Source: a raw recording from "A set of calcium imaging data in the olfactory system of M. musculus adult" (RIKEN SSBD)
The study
In vivo two-photon GCaMP imaging at several levels of the adult mouse olfactory system, comparing activity during nasal airflow (natural breathing, artificial sniffing or continuous flow) and during odors at several dilutions.

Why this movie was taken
It is one odor trial of a series, with jasmone at 1:100 (dilution inferred from the file name), in a living tracheotomized mouse. The signal is GCaMP3 (brighter when calcium rises) in the olfactory bulb, inferred to be in mitral/tufted cell dendrites in glomeruli; no structure is labelled in the frames. Artificial sniffing is inferred at one cycle per 0.6 s, too fast for this scan to resolve; fast flicker or banding may be aliasing. Both panels show the same 509 x 509 µm field. Left: fluorescence in gray, fixed contrast. Right: dF/F against the mean of 48-53 s (black no change, red +30%, yellow +80%, white +150% or more, blue -25%, cyan -50%). There are 88 frames, 0.429 s apart, as a 3-frame running mean, covering 39.9 to 77.3 s of an 81 s recording. Odor times are not recorded; onset is inferred at about 55 s, offset is unknown. No motion or bleaching correction.

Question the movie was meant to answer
Does calcium signal change around the odor presentation, and if so where, when and in which direction?

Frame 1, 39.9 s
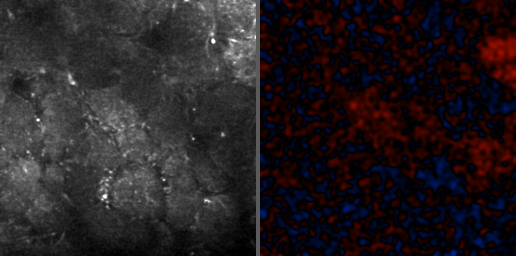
The mouse olfactory bulb is being imaged at the glomerular layer, where axons of olfactory sensory neurons sharing one receptor type converge on the dendritic tufts of mitral and tufted cells. Rounded patches of GCaMP3-bearing neuropil, the clearest about 100 µm across and rimmed by bright puncta, are probably individual glomeruli; the dark gaps may be vessels or unlabelled periglomerular cells. Sensory axons release glutamate onto the tufts, and the resulting depolarization admits calcium, while local interneurons can suppress the same tufts or their inputs. Each glomerulus therefore reports one receptor channel, shaped by inhibition. In other work, sensory neurons also respond to airflow pressure (PMC8007577), so artificial sniffing alone can drive some glomeruli. The trial asks how jasmone changes activity on top of that drive.

The bulb is now in its pre-odor state, about 15 s before the inferred onset, and it is not uniformly quiet. The bright neuropil at the field's edge sits about 10-15% above its 48–53 s level, a central patch and a third patch between them and the margin about 5-10%, and a small patch beside the large round glomerulus a few percent below. The rest fluctuates around zero. This patchiness fits airflow-driven or spontaneous activity, although slow focal drift or bleaching in the brightest neuropil could contribute.

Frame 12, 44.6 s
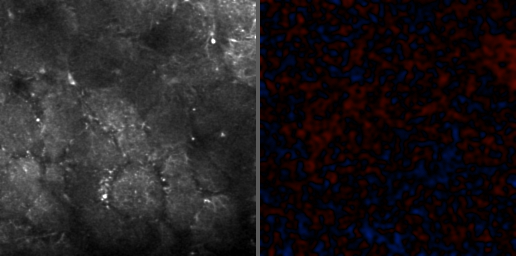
The bulb is still in its pre-odor state, and its activity waxes and wanes without switching to a new level. The glomerular neuropil at the bright edge of the field is weaker than at 39.9 s, but it did not simply decay: its calcium signal faded and returned about every 1.5 s, and is modestly raised again now. That argues against my earlier suggestion of steady decline, bleaching or drift for this patch.

A 0.6 s sniff sampled every 0.43 s would alias to about that period, so sniff-locked sensory input is the likeliest driver, although breathing-related tissue movement could mimic it. The lower corner patch brightened when the edge patch was dim. Different glomeruli may prefer different sniff phases, but scanning them at different moments within each frame could create the same offset.

The central patch remains only faintly raised and the third has sunk into the noise. Any jasmone response must outlast this rhythm.

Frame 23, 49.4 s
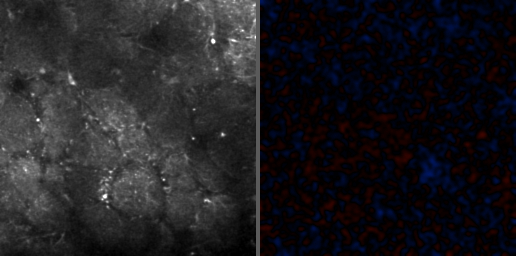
The bulb is still in its pre-odor state, with sniff-like modulation continuing but no glomerulus switching on. The GCaMP3 signal in the edge neuropil faded by 45.5 s, peaked weakly near 45.9 and 47.6 s, dipped below reference at 48.5 s and is now back near it. This fits the aliased sniff rhythm proposed earlier, and the central patch has almost settled too. The swings are only a few percent, but a three-frame average removes most of a 1.5 s rhythm, so the underlying sniff modulation is probably several times larger.

One small glomerulus-sized patch, about 50 µm across and beside the large round glomerulus, behaves differently. It is about 5% below its own reference now, and it has been low for much of the recording, already at 39.9–41.2 s and most steadily from 44.6 s. Fresh inhibition by periglomerular cells is therefore unlikely, and the raw fluorescence shows no obvious drop. Because the reference averages 48–53 s, this tuft neuropil more probably becomes brighter later in that window, through spontaneous or airflow-driven input. If so, its reference is raised, and any jasmone response there would be underestimated.

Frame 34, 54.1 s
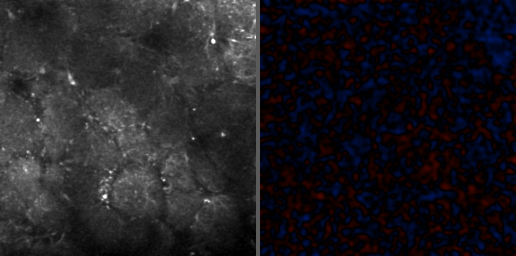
The bulb is still in its pre-odor state, but neighbouring glomeruli now drift in opposite directions, so baseline activity is local rather than a shared rise. The small patch beside the large round glomerulus returned to reference by 50.2 s, stood about 4% above it by 51.5–51.9 s and is now only faintly raised, and its raw neuropil also looks slightly brighter than at 49.4 s. This supports the earlier idea that later brightening raised its reference, making fresh inhibition at 49.4 s less likely.

An adjacent glomerulus-sized patch toward the field's center was slightly up at 50.6–51.1 s, then 3-5% below reference at 52.4–53.2 s, and has recovered. Lateral inhibition through short-axon and periglomerular cells could produce this contrast, but independent spontaneous input or different aliased sniff phases could too.

The edge neuropil rose weakly at 51.9 s and is now below reference, probably still rhythmic. None of these changes, about 5% at most when averaged over a patch, yet resembles a jasmone response.

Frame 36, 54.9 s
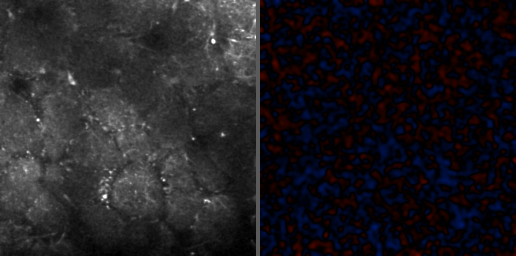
The bulb is still at its baseline, with no glomerulus responding on the eve of the inferred jasmone onset. The edge neuropil dipped further below reference at 54.5 s and had largely recovered by 54.9 s. One brief trough fits the aliased sniff rhythm proposed earlier better than sustained inhibition, although tissue movement remains possible.

The small patch beside the large round glomerulus went from faintly raised to slightly below reference, while its raw neuropil looks almost unchanged. Its tufts have probably just lost a little spontaneous or airflow-driven input, and a change this small is close to the frame-to-frame flicker.

The three-frame average already reaches slightly past 55 s, so any odor-evoked calcium is either absent or still too small to see. That is expected if jasmone has not yet arrived: it must be drawn into the nose, dissolve in mucus and excite sensory neurons before the tufts can respond.

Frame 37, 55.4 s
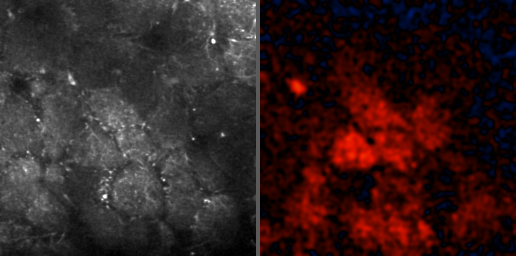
The bulb is now responding: within a single frame, calcium rises in many glomeruli at once, at the inferred jasmone onset. Tuft neuropil across the center and lower field is raised by roughly 10–30%, far more coherently than the earlier rhythm. Among the large tufts the strongest is a glomerulus diagonally next to the large round one, and raw GCaMP3 fluorescence brightens there too. Jasmone has probably reached sensory neurons with several receptor types, whose glutamate is depolarizing these tufts. A high odor concentration could recruit many channels, though out-of-focus neuropil may fill some of the spread.

The response is already uneven. The large round glomerulus rises only about 9%, while a separate patch about 30 µm across reaches about 30% beside a dark gap, perhaps a small glomerulus or a juxtaglomerular cell. The upper central and edge neuropil is still at or slightly below reference; that may only mean the scan passed it before the odor arrived, so its silence is not yet evidence of selectivity or early lateral inhibition. Tissue outlines barely shift, so movement is an unlikely cause. The running average probably still understates the rise.

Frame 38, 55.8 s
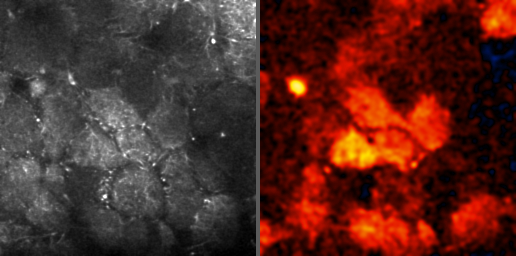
The jasmone response is still building, and it is now sorted by glomerulus. Calcium in the strongest tuft, diagonally next to the large round glomerulus, has more than doubled its rise to about 65%, and its neighbours reach about 35–45%. Dark borders now separate them, so out-of-focus spread cannot explain most of the pattern. Each tuft probably follows its own sensory input, though the running average would also turn an abrupt step into this ramp.

A corner glomerulus in the edge neuropil has jumped from about reference to roughly 40%, while the neuropil beside it stays slightly below reference. I earlier treated this edge as one unit, but it contains at least two channels. The corner's later rise need not mean slower receptor recruitment: the lag grows smoothly across the field from row to row, regardless of glomerular borders, and recurs in two repeat trials, as expected if the odor arrives while a frame is being scanned. Lateral inhibition could hold the corner's neighbour down, but the sniff rhythm remains possible.

The small patch beside the dark gap is already near 100% at its core and visibly brighter in raw fluorescence, whereas the large round glomerulus reaches only about 15%, so jasmone drive is selective.

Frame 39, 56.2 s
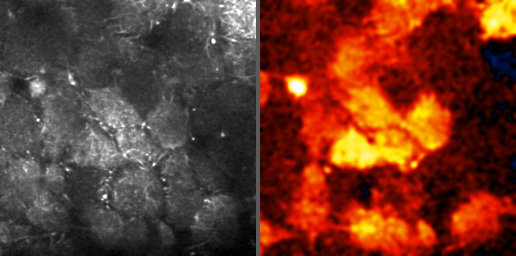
The jasmone response is still growing and has now spread through most of the responsive field. Neuropil in the upper central field, about 20% above reference at 55.8 s, reaches about 40-55%, with sharp borders against a dark neighbour. These tufts look like a second group, but they trail by less than one frame and in proportion to where they lie along the scan, so they may be driven at the same moment as the rest.

The strongest tuft has climbed to about 95% and its neighbours to about 60-70%. Its nearly equal steps since 54.9 s could still be one abrupt rise smoothed over three frames. The lower corner glomerulus follows nearly the same time course to only about 35%, so channels so far differ clearly in size but not in timing. Size probably reflects how well each receptor binds jasmone and how strongly local inhibition is engaged.

The core of the small patch beside the dark gap reaches the 150% limit, so its peak is no longer readable. The neuropil bordering the edge's corner glomerulus stays about 3% below reference while that glomerulus rises to about 85-90%. Lateral inhibition is a little more plausible, but a slow rhythm trough remains possible. The large round glomerulus still responds weakly, at about 18%.

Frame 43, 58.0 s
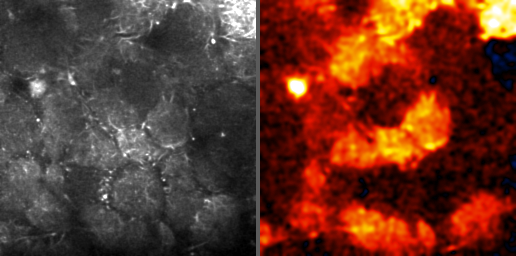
The jasmone response is now splitting into transient and sustained channels. The elongated glomerulus just above the strongest tuft was raised about 60-70% until 56.7 s, then lost its calcium signal and is now only about 10% above reference, with its raw neuropil visibly dimmer. A glomerulus cut by the field's edge, beyond the dark gap, follows it, falling from about 40% to 13%. The strongest tuft held near 100% to 56.7 s and has roughly halved. The small middle glomerulus and the round one to its side stay higher, though they too have slipped, from about 80 to 65% and from about 70 to 55%.

Odor removal alone cannot explain this, because the upper central glomeruli, up since 56.2 s, still hold about 60-65% and the edge's corner glomerulus about 120-130%. Receptor adaptation, depolarization block of strongly driven sensory axons, or GABAergic inhibition of their terminals or the tufts could each cut responses short.

The large round glomerulus has lost most of its weak early rise. The neuropil beside the corner glomerulus partly recovered around 56.7-57.1 s, then dipped again, so rhythm probably contributes alongside any steady lateral inhibition.

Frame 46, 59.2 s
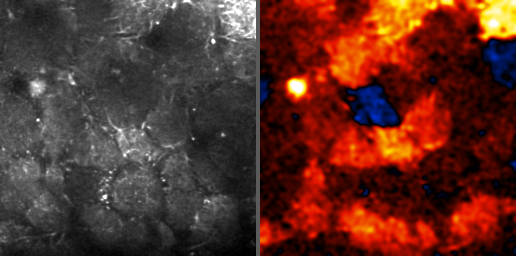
Inhibition, or a loss of tonic drive, is now pushing one excited glomerulus below its own baseline. The elongated glomerulus above the strongest tuft dips patchily by 58.4 s, then across most of its area, reaching about 10% below reference, and its raw neuropil darkens. The glomerulus at the field's edge beyond the dark gap crosses below baseline at the same time, by about 6%. Merely ending the jasmone response would return calcium only to baseline, so ongoing or airflow-driven activity must also have been cut. GABAergic interneurons could silence these tufts or their sensory terminals; depolarization block or adaptation of the sensory axons could also remove airflow drive.

The glomeruli along the elongated one's lower border stay raised, arguing against general signal loss. The round one falls to about 27%, while the small middle one still holds about 55%. The upper central group is also slipping in part, but the edge's corner glomerulus stays above 100%.

Beside that corner glomerulus, suppression deepens from about 2 to 7% below reference between 58.0 and 59.2 s. That favors added inhibition, though the interval is shorter than one aliased cycle.

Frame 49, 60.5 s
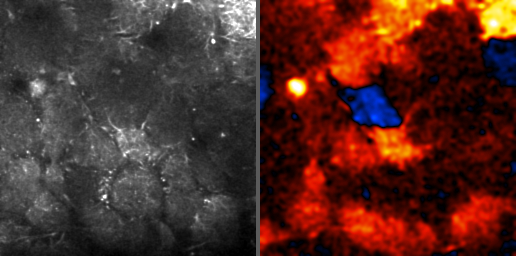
The jasmone response is being cut off one glomerulus at a time: the smaller round one, beside the middle glomerulus, is now following the elongated one down. Its calcium falls steadily from about 27% to 8% above reference, and its raw neuropil darkens. The adjoining middle glomerulus stays near 50%, so odor loss alone is unlikely; input and inhibition probably differ between channels. The round glomerulus has not gone below reference, so a finished response could still explain it.

The elongated glomerulus sinks more deeply and uniformly, to about 15% below reference, and the glomerulus at the field's edge beyond the dark gap sinks with it, to about 12%. This suppression has outlasted one aliased sniff cycle, so a rhythm trough is unlikely, but GABAergic inhibition and loss of sensory drive still cannot be separated.

Beside the persistently active corner glomerulus, suppression lightens at 59.7 s and partly returns, so rhythm probably rides on sustained inhibition, qualifying my last note. The upper central group declines slightly.

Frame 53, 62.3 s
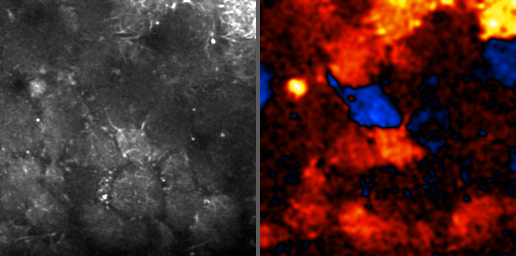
The small round glomerulus now reaches its own baseline and begins to cross it, about 3 s after the elongated one. Its calcium dips first at the margin facing the elongated glomerulus around 61.4 s, then in a patchy ring only a few percent below reference by 62.3 s, with about two fifths of its area negative. A finished response could nearly account for this; if the dip deepens, some ongoing drive has been removed too, by GABAergic interneurons or by adaptation or depolarization block of its sensory axons. The ring could mean uneven inhibition within the tuft, but a signal this weak is partly noise.

The middle glomerulus still holds about 40%, and a thin raised process, probably a dendrite from it, runs between its two neighbours. Suppression therefore respects glomerular identity, which argues against a broad blood-flow or focus change. Excitation elsewhere mostly fades slowly, while the elongated glomerulus sinks only slowly now, to about 15-20% below reference. A compact bright structure just beyond its upper end, raised by about 40% early in the response, has also crossed below reference, to about 10%.

Beside the corner glomerulus, suppression eases at 61.0 s and returns without reaching baseline, again fitting rhythm over sustained inhibition.

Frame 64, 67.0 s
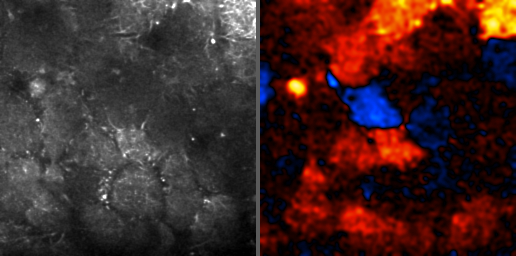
The jasmone response has settled into a slowly sagging plateau, with excited and suppressed glomeruli side by side for nearly 5 s. GCaMP3 signal normally decays within about a second (decay rates of such indicators are 1–5 per second, PMC4630588), so this probably needs continuing sensory or network drive, with jasmone perhaps still present. The corner glomerulus stays near 70%, and the upper central group, middle glomerulus and lower patches lose only several percent to settle at about 20-45%, consistent with slow adaptation.

The dip consolidates in the small round glomerulus: the patchy ring fills in over 63-67 s, until about three quarters of its area is negative. That makes inhibition confined to the tuft's rim unlikely; the ring was probably uneven onset or noise. Its depth is only about 4%, however, and two repeat trials show this glomerulus stopping at baseline, so the loss of its tonic drive is marginal. The elongated glomerulus keeps sinking slowly, to about 20% below, so it has not yet met a floor, and the compact structure beyond its upper end reaches a similar depth. The neuropil beside the corner glomerulus stays suppressed throughout, favoring sustained inhibition more than my last note did. Weak negative flecks now spread through poorly responding neuropil, where slight bleaching or drift could contribute.

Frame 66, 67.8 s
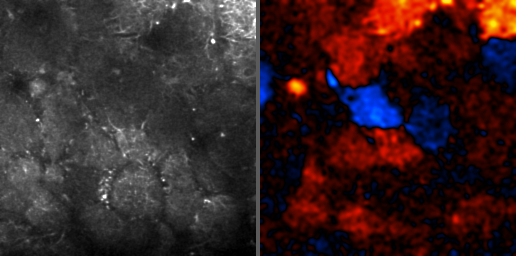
The jasmone plateau is now giving way: excited glomeruli lose calcium together within 0.8 s, after nearly 5 s of slow fading. The middle glomerulus drops from about 33% to 19% above reference, the upper central group and lower patches also weaken, and the small structure beside the dark gap falls from about 75% to 45%, with raw GCaMP3 dimming too. Such a shared decline suggests that jasmone is starting to leave the nose, lowering sensory input to many channels at once. Two repeat trials drop at this same time, as a scheduled end of the odor would predict. Synchronous adaptation is less likely, but a trough of the aliased sniff rhythm could still contribute over so short an interval.

The suppressed glomeruli do not rebound. The elongated one stays about 20% below reference, and the small round one becomes more uniformly, though still weakly, negative. If odor drive is ending, the suppression of the elongated one, by inhibition or sensory-axon block, outlasts it; a slight focal shift could add to the downward trend, though tissue outlines hold steady.

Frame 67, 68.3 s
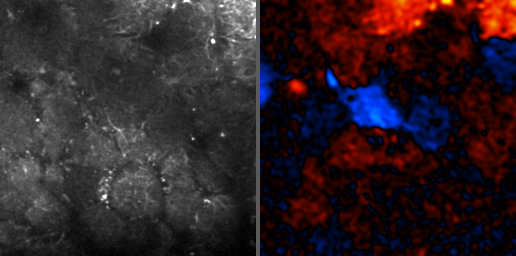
The jasmone response is now clearly unwinding, because excited glomeruli keep losing calcium instead of recovering. The middle glomerulus falls from about 19% to near baseline, the small structure beside the dark gap from about 45% to 20%, and the lower patches break up into near-baseline flecks. The decline has now run for about 1.3 s, longer than the falling half of the aliased sniff cycle, so a rhythm trough is less likely and waning odor drive more so. The outer part of the upper central group and the corner glomerulus still hold about 30-35%, whereas the inner part falls to about 10%. Being scanned earlier in the frame gives the first two a small delay; beyond that, their receptors may release jasmone more slowly or respond to lower concentrations.

Inhibition does not lift with excitation: the elongated glomerulus stays about 22% below reference. A glomerulus-sized patch beside it, near baseline at 67.8 s, slips to about 3% below. Fading excitation may be unmasking inhibition there, but the dip is weak and must persist to count.

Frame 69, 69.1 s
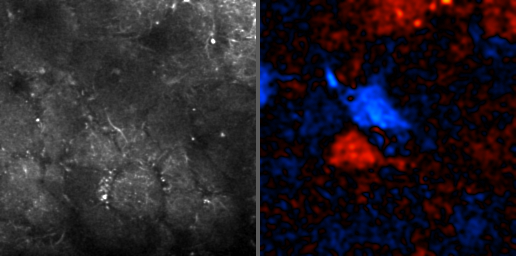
The bulb is now producing an offset-like response: one glomerulus regains calcium while the others keep losing it. The tuft below the elongated glomerulus, the strongest of the large early responders, doubles from about 11% to 24% above reference within 0.8 s, with sharp borders. Falling jasmone could relieve depolarization block of its sensory axons or release it from inhibition. One sniff-cycle upswing remains possible, but most neighbours do not share it.

Elsewhere, waning odor drive still explains the decline. The structure beside the dark gap is almost back to baseline, and the middle glomerulus breaks into positive and negative fragments just below zero. The corner glomerulus also falls steeply, to about 10%, so its slower fading in my last note was only a delay.

Recovery is uneven: the small round glomerulus returns to its baseline from a shallow dip, while the elongated one stays about 23% below. The weak dip in the patch beside it persists near 5%, making it more credible, though drift could contribute.

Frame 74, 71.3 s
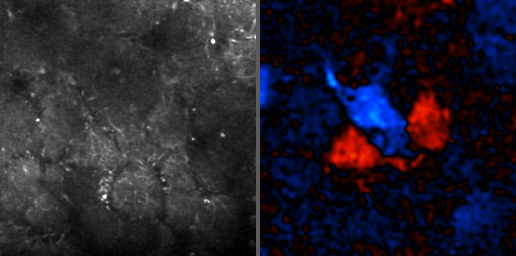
The small round glomerulus has passed from a marginal dip into rebound excitation. It reaches baseline by 69.1-69.6 s, begins rising by 70.0 s and climbs to about 20% above reference by 71.3 s, with a sharp border and brighter raw neuropil. Meanwhile the tuft below the elongated glomerulus holds its offset-like gain, now about 27%, for more than one aliased sniff cycle, making the upswing I left open unlikely. Both late rises recur at the same times in two repeat trials.

Both glomeruli were excited early and then cut back. The order of recovery roughly reverses the order of shutdown: the elongated one, silenced first, is still about 24% below. This fits sensory axons emerging from depolarization block as jasmone falls, with the most sensitive channels probably blocked longest. Release from GABAergic inhibition remains possible.

The middle glomerulus, wedged between the two rising ones, instead sinks to about 10% below reference, and the upper central group nearly reaches baseline. The edge's corner glomerulus and the lower corner glomerulus also become weakly negative, by 7-9%, through after-suppression, lost tonic drive or slight drift.

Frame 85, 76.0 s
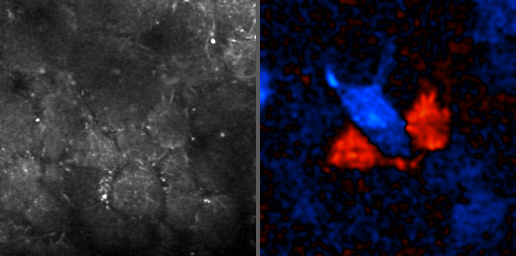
The bulb has settled into an after-odor state in which two glomeruli stay excited beside two that stay suppressed. The small round glomerulus gains calcium until about 73 s, reaching roughly 25% above reference, then holds. The tuft below the elongated glomerulus climbs to about 35%, fading slightly at the end. GCaMP3 decay is too fast to sustain this for seconds, so sensory input or tuft firing probably continues, perhaps driven by residual jasmone at a concentration that no longer blocks these channels.

The middle glomerulus completes its switch: the last gap in its dip fills by about 73.4 s, and it holds about 10% below. It was excited while odor drive was high and fell as that drive waned, so depolarization block fits it poorly. Lateral inhibition recruited by its rebounding neighbours is more plausible, though loss of tonic drive remains possible.

The elongated glomerulus, about 23% below, shows no recovery, so the reversed recovery order I proposed remains incomplete. Sharp glomerular borders argue against drift, except perhaps in the weakly negative margins.

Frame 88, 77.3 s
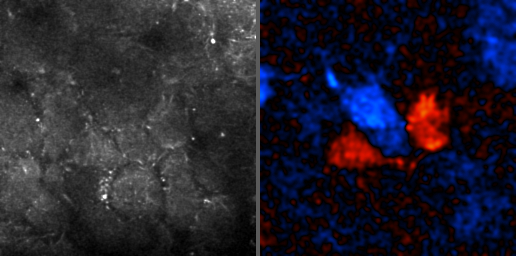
The two rebounding glomeruli are beginning to part ways. The small round one stays near 25% above reference, with slightly higher calcium along its lower margin and upper projections. The tuft below the elongated glomerulus slips from about 30% at 76.4 s to roughly 22%. Residual jasmone could still drive both, but their channels probably differ in sensitivity, adaptation or inhibition. The fall spans less than one aliased sniff cycle, so a rhythmic dip is possible.

The elongated glomerulus remains about 23% below reference and the middle one about 10%. The middle glomerulus gains no clear relief as one neighbour fades, but about a second is too short to test lateral inhibition. The weakly negative lower patch becomes more broken and slightly shallower while the edge neuropil dips to about 13% below. That edge still swings at the aliased sniff period, so its dip is probably a rhythm trough; opposite trends in the two patches also fit uniform bleaching poorly.

The recording therefore ends before full recovery: jasmone's effect is local and bidirectional, and some glomeruli reverse sign as the response wanes.

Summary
Each glomerulus collects sensory axons of one receptor type onto mitral/tufted dendrites, so its calcium reports that channel's drive as shaped by local inhibition. From 39.9 to 54.9 s, activity fluctuated weakly, in the edge neuropil with the 1.5 s period expected of aliased sniffing. At 55.4 s calcium began to rise in many glomeruli at once; upper central and edge glomeruli appeared up to one frame later, a lag that scan order explains. Responses then diverged. The elongated glomerulus was excited until 56.7 s, then fell below baseline from about 58.4 s to the end, reaching about 23% below. The small round glomerulus was cut back to baseline by about 61.4 s and dipped only marginally under it, while others held a slowly sagging plateau until 67 s. Excitation then waned widely, probably as jasmone cleared. During this decline, the tuft below the elongated glomerulus regained calcium (69.1 s), the small round one rebounded (from 70.0 s), and the middle one became suppressed (from about 68.7 s, uniformly by 71–73 s). At 77.3 s two glomeruli were excited beside two suppressed ones. Depolarization block or adaptation of sensory axons, GABAergic inhibition and lost tonic drive could all contribute.

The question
Yes, calcium changes around the inferred odor presentation, in both directions. The movie answers where, when and in which direction clearly, but cause only partly. Widespread excitation begins at 55.4 s, against the weak baseline at 39.9 s. By 59.2 s strong excitation surrounds suppression in the elongated glomerulus and in the neuropil beside the corner glomerulus. At 68.3 s excitation is fading while suppression persists and has deepened; at 77.3 s late excitation and suppression coexist. Sharp glomerular borders and opposite signs argue against drift or bleaching, except in weakly negative margins. Two repeat trials of the same odor in the same field reproduce the onset, the shutdown of the elongated glomerulus, the shared decline at 67–68 s and both rebounds, so these are locked to the trial. Unrecorded odor times and no blank-air control still prevent firm assignment to jasmone or its offset.

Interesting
1. Early excitation, cut-off and late rebound follow in sequence in the small round glomerulus, which was shut down after the elongated one; all three trials agree. Sensitive channels may enter depolarization block first. In other work, inhibition within and between glomeruli can explain why the most sensitive mitral/tufted glomeruli weaken at high concentration (PMC11908152), so block is not the only candidate. Moderately unsure: the elongated one never recovers within this movie. Test with a dilution series, longer recording and calcium imaging of sensory axons; weaker jasmone should abolish the shutdown, and only block or adaptation should show in the axons as lost input.

2. The middle glomerulus switches from excited to suppressed as two neighbours regain calcium. This could be lateral inhibition. Timing is clear and repeats, cause uncertain. Test by blocking GABA receptors locally or activating one neighbour optogenetically.

3. A compact bright structure just beyond the elongated glomerulus's upper end is bright at 39.9 s, rises about 40% by 56.7 s, is still raised at 59.2 s, crosses below baseline near 61.4 s and ends about 30% below. Its course lags the elongated glomerulus by about 2-3 s, while other bright puncta keep their brightness, so a focus shift is unlikely. It may be a cell body or dendrite serving that glomerulus, so suppression would reach the bulb's own neurons. The dimming is clear and repeats, its identity a guess. Test by single-cell filling and recording its spikes.

